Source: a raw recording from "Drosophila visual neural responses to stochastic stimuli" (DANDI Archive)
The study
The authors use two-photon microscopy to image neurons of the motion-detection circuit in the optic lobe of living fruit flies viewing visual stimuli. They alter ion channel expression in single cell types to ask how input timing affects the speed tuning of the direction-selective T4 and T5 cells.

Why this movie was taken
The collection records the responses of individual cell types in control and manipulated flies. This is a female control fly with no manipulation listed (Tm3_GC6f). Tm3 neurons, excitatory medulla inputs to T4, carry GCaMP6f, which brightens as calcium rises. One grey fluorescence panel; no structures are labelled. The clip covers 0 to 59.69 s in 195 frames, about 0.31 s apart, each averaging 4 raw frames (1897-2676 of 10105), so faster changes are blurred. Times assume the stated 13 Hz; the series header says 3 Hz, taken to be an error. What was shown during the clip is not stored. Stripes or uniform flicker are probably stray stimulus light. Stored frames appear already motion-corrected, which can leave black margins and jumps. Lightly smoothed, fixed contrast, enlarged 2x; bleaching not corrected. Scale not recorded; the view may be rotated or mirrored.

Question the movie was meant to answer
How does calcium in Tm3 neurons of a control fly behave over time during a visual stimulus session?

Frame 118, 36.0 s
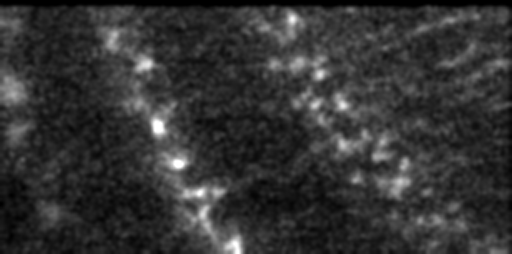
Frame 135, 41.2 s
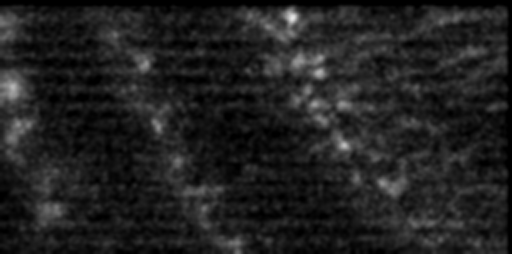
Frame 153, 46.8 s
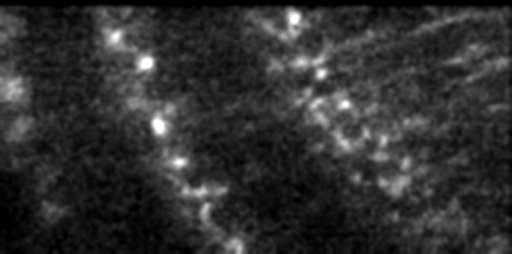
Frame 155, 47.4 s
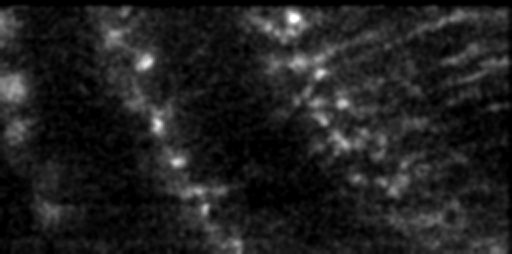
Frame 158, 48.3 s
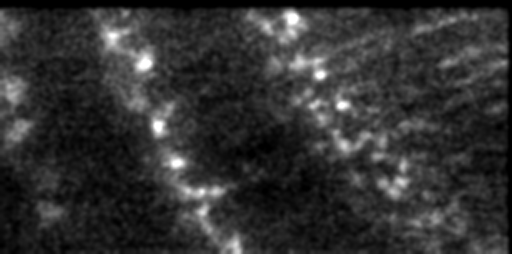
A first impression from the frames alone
Neighbouring Tm3 terminals have different, repeating time courses within a raised phase. Seen: at 36.0, 45.8 and 56.0 s the middle bead is already brighter than the uppermost bead. The uppermost bead catches up by 37.2, 46.8 and 57.8 s and is the brighter one at 59.7 s. It is also the brighter one late in earlier phases (0.0 and 10.2 s). At 45.8–46.8 s the upper beads gain about a third while the forked process hardly changes. Inference: terminals of different Tm3 cells may differ in onset delay or adaptation, or they may see different parts of a spatially structured stimulus. The notes treat M10 mostly as one synchronous population. At 5.8 s both beads look saturated, so that onset does not test the idea.

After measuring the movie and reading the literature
Weak onset-order difference between two Tm3 beads
Two neighbouring Tm3 contacts in one fly brighten almost in unison, the upper one lagging slightly in four of six rises, a difference too small here to separate from the microscope's line-by-line scanning and chance.

Tm3 terminals in the presumed M10 row rise and fall together about every 10 s. The reader thought the uppermost bead follows its own course relative to the middle bead. The tests that could name a cause, receptive-field maps against the stimulus log, and raw 13 Hz frames with known scan direction, cannot be run here.

The quoted order is partly there. The middle bead leads at 36.0, 45.8 and 56.0 s and the upper bead is brighter at 59.7, 10.2 and 0.0 s. Using never-saturated pixels, the upper bead gains clearly on the middle one in 4 of 6 cycles; two show nothing. The sign-flip p is 0.03-0.09, and the upper bead is dimmer at onset in 3 to 5 of 6 cycles, depending on which frame is called the onset. Across all M10 pairs there is no excess over sign-flipped data. One claim fails: the fork gains as much as the beads between 45.8 and 46.8 s. The shared response dominates, r=0.88 for this pair.

The processing could have produced or enlarged the effect. A 13 Hz frame is drawn line by line in up to 77 ms, so if lines run top to bottom the upper bead looks 19 ms late; the measured lag is 45 ms (CI 9-89). Averaging four frames makes a lag of tens of milliseconds visible as a dim first frame. The clip is 6 cycles taken from a much longer recording, and the brightest displayed pixels are clipped, though not those used here.

Is scanning enough? A simulated 19 ms lag gives a smaller onset-frame change than seen (-0.03 against -0.205, p=0.02). But per-cycle M10 slopes do not differ from the scan prediction (p=0.28), and late-minus-early falls with row in only 3 of 6 cycles. In the right band the slope exceeds scanning in 6 of 6 cycles, and 6 of 15 same-row pairs, free of scan delay, differ. That supports real spatial differences there, not in the row of the finding.

Other movies are mixed. Late-minus-early falls with row in the left band of the same fly (5 of 5 cycles) and of another control fly (6 of 6), but other2 has no repeating map and the RNAi fly's slopes contradict the scan prediction. The bead pair itself could not be found elsewhere.

So a small order difference is seen in one fly; its cause is untested. Scan timing with a modest stimulus-position difference is the likeliest account. The nearest opened paper shows column-to-column variability in Tm9 (PMC10882054). The source paper could not be opened. A clearer feature, not the reader's claim, is that the right band rises later and holds longer than M10 in 6 of 6 cycles.

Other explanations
- Scan order plus noise and chosen frames, about 35%. For: right sign in main, M10 slope compatible with it (p=0.28), lag CI includes 19 ms. Against: simulated scan lag is too small for the onset frame; right band exceeds it; in other4 slopes were +65, -18, +17, +37, +36, +53 against a predicted -30 (p=0.004), so either scan direction is not as assumed or other gradients override it. other2 does not count as support: its lags are too noisy (SD 1.2 s).
- Intrinsic delay or adaptation differences between Tm3 cells, about 10%. For: same-row differences in the right band. Against: weak M10 pair statistics; peaks are not known to be single cells and may mix layers.
- Depth shift tied to onset, about 5%; cannot be tested. In-plane shifts are within 0.15 px by phase, and correction leaves 0.110 of 0.124.
- Saturation, about 2%: never-saturated pixels agree (t 2.9 against 1.8 in cores).
- Stray light or background, about 3%: same-row background subtracted.

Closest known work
Nearest opened: PMC10882054 (passages), Heterogeneity of synaptic connectivity in the fly visual system. Same: a columnar cell type, Tm9, is functionally variable between columns. Differs: OFF pathway, not Tm3; no spatial organisation of its variable inputs; Tm1 and Tm2 described as having similar kinetics across columns. Left as new: only a weak, unexplained onset-order difference in Tm3 in one movie.
- PMC12957902 (passages): review of heterogeneity within fly visual cell types; its Tm3 passage is about cell number.
- PMC6823504 (abstract only): uses known measurement times within a slow scan; relevant to scan timing.
- PMC13211874 (opened): no match for Tm3.
- PMC5435463 (abstract only): T4 input connectome.

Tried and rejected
- All M10 pairs: 7 of 45, not above flips (up to 13).
- Onset definition varied: p 0.03-0.09.
- Per-cycle M10 slope against scan prediction: p=0.28. My earlier pooled slope error treated peaks as independent.
- Same-row pairs: main 6 of 15, other5 2 of 15, other3 0 of 1, other2 2 of 44, other4 8 of 28 at p<0.05, flip means 0.8, 0.7, 0, 1.9, 1.5. Pairs share peaks; the "max" in checks includes the unflipped data, so I use only the means. The hand-picked pair (346,143)/(383,140) fails (p=0.12); (293,17)/(270,25) passes (p=0.02).
- Within-phase fluctuations do not repeat across cycles (r -0.78 to 0.72) and main vs other3 r is 0.29-0.39, so shared stimulus timing could not align flies.
- other3 grey steps are 25 raw units on a dim band: weak replicate.

